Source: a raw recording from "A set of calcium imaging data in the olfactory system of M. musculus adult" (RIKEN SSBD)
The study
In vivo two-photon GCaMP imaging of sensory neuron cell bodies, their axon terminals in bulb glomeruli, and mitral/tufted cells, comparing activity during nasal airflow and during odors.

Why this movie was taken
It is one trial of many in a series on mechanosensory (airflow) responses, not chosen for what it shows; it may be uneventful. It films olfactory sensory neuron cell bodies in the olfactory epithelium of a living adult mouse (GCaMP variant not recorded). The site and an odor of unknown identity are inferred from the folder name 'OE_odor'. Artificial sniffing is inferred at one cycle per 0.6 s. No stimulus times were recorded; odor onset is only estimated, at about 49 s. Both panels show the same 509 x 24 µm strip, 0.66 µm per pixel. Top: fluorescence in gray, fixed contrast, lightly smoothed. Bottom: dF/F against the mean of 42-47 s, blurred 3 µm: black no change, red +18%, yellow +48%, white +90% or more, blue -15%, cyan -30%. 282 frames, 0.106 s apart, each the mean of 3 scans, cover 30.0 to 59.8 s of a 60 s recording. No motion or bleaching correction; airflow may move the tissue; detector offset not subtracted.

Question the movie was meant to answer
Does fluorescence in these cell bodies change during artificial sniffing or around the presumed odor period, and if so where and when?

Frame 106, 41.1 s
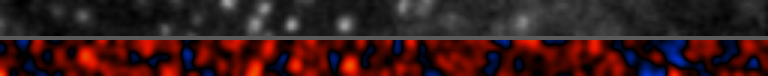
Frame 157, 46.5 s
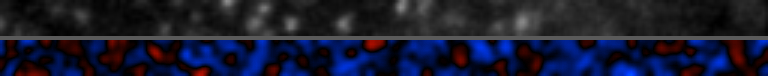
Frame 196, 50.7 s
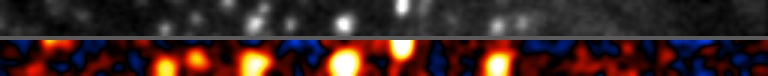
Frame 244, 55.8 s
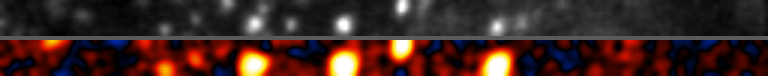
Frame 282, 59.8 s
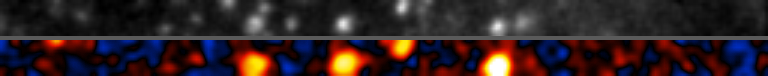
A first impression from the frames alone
Early responders hold calcium longest, late responders lose it first, and the ranking roughly follows position along the epithelium. Seen: the cell beside the formerly brightest soma starts first (about 48.4 s) and is still above the scale ceiling at 59.8 s. Three mid-strip cells start next and are declining at the end. The fading pair, about 20 µm apart, starts last (about 49.1 s) and fades from about 52 s. Onset, strength and persistence therefore rank together. Established: one receptor type is typical per neuron, and high affinity can give both early crossing and late release as odor rises and clears. Inference: a single variable, receptor sensitivity, could explain the whole ranking. Because position ranks almost the same way, a local odor gradient is a rival. My notes record the same early fading and holding in three other trials, which argues against focus drift.

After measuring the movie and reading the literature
Smell cells that start first stop last
In one patch of a living mouse's nose, six clearly responding smell cells kept nearly the same order in all four repeats: those whose calcium rose first during a presumed odor also stayed active longest, for a reason this experiment cannot settle.

The tests that would settle the cause cannot be run: no measured concentrations, reversed airflow, odor-free trial, odor timing or second animal is available. What follows concerns six clear cells in one field, over four trials.

Those six olfactory neurons light up at about 48.4-48.9 s, presumably because odor arrived. The first reader saw that early starters hold their calcium longest, and thought strength and position rank the same way. The first part holds: in each of the four trials, 14 of 15 cell pairs obey it. Averages run from 48.46 s with 0.82 of peak left at the end, to 48.84 s with 0.22 left. Varying the assumed display gamma, cell outline and background did not remove it in 12 of 12 settings. Noise-matched controls show the fading pair truly starts later than the two earliest cells; its onset time alone does not separate it from the slowest middle cell.

Strength is not clearly related (rho 0.60, p 0.21). Position shows a trend in the six (rho 0.77, p 0.07), weakened only by one weak far-left cell that holds its signal. That cell's onset is early on the four-trial average but scatters by half a second between trials, and in the main movie it is not early. With it, 17 to 20 of 21 pairs agree; a still weaker cell lowers agreement further, to 17 of 28 in the main movie.

The first reader also missed a reversal: the earliest cell is last to reach 80% of its peak, in four of four trials.

That reversal restricts the explanations. If cells differed only in calcium clearance, or only in simple adaptation, slow cells would cross 10% last; they cross first. A static indicator nonlinearity cannot shift peak times. One sensitivity value per cell, with a shared odor pulse and calcium decay, gives the onset order and peak spread. But clearance plus an independent delay predicts held-out trials slightly better (0.0497 against 0.0514), using one more value per cell, and all of these lie within trial scatter. I therefore put sensitivity at about 0.45, as an inference.

The likely source paper could not be read. The nearest paper opened, PMC12236928, links early activation to sensitivity in mouse glomeruli. What remains new is the onset-to-persistence order in sensory cell bodies; I found no report of it, but searches were limited. It is probably a new case of a known principle. Testing several measured concentrations would decide: dilution should make holding cells behave like fading ones.

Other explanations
1. Calcium clearance or buffering differs by cell under a common drive. For: explains slow rise with slow decay; held-out rms 0.0565 is within trial scatter. Against: wrong onset order (F497 last at 48.85 s; observed first at 48.46 s). Alone about 0.03. With an independent delay per cell it fits held-out trials best (0.0497, onset rho 0.77): about 0.25.

2. Receptor-specific adaptation. For: fading begins about 50.5 s, perhaps with odor still on; odor offset unknown. Against: alone it gives the wrong onset order (rho -0.89, rms 0.0602); with a delay, rms 0.0535 and rho 0.67. Only one simple form was tried. About 0.12.

3. Local odor gradient or depth. For: position trend in the six clear cells (rho 0.77, p 0.07). Against: W55's persistence at the far left, one weak cell. A 0.4 s lag over a few hundred um is slow for nasal air (inference), but mucus or depth could act cell by cell. Reversed airflow not available. About 0.1.

4. Static indicator nonlinearity on one common drive. Against: cannot move peaks, yet they span 50.3-54.7 s; held-out rms 0.107. Under 0.03.

5. Detection threshold, drift, bleaching, clipping, display scaling. Against: noise-matched controls against F497 and C254, nearly flat non-responders, 4 of 4 trials, 12 of 12 processing settings. About 0.03.

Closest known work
Nearest opened: PMC12236928: mouse bulb glomeruli. Earliest-activated channels are treated as the most sensitive; larger responses start earlier, including in presynaptic OSN GCaMP; OSNs are simulated with Hill curves during a rising odor. Same: sensitivity-to-latency logic. Left as new: in six OSN cell bodies, onset order predicts persistence over about 10 s, with the earliest cell rising slowest. Not new: that sensitivity sets latency. No onset-persistence relation in the passages read.

PMC7335155 (opened): two-photon imaging of mouse OSN somata in the epithelium, with dose responses and time courses. Same preparation. Differs: uses peak or mean dF/F; no onset-duration relation in the passages read.

PMC3499765 (opened): Drosophila OSN temporal dynamics and sensitivity depend on the receptor expressed; the more sensitive receptor class is also faster. Differs: insect spikes, brief pulses, receptor families.

PMC8059884 (opened): glutamate input to mitral/tufted cells varies in onset latency and duration, with OSN terminals showing a similar onset range. Differs: bulb, per inhalation.

PMC8085013 (opened): OSN GCaMP3 responses to timed pulses with one known receptor. Differs: one receptor, dissected tissue, no ranking across cells.

PMC9352350 (opened): glomerular sensitivity map; leaves receptor-odorant identity versus dynamics for future work.

PMC7378796 (opened): sniff-locking of OSNs; cites Iwata 2017.

PMC6597857 and PMC4585128 (seen in search only; not opened): inhalation-linked dynamics and peripheral habituation.

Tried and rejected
Response amplitude as the ordering variable (no clear correlation). Position (not rejected in the six cells, weakened by one extra cell). Late onset as a noise-threshold effect (rejected against F497 and C254, marginal for E401, not for D343 by 10% time). Per-cell delay only or no per-cell variable (rms 0.10 and 0.13). Clearance alone and simple adaptation alone (wrong onset order). Static nonlinearity (wrong peak times). Drift, clipping and processing choices. Half-rise time as onset measure (no relation). W55 and X35 as single-trial evidence on onset (too noisy). Clearance plus delay was tried and NOT rejected.

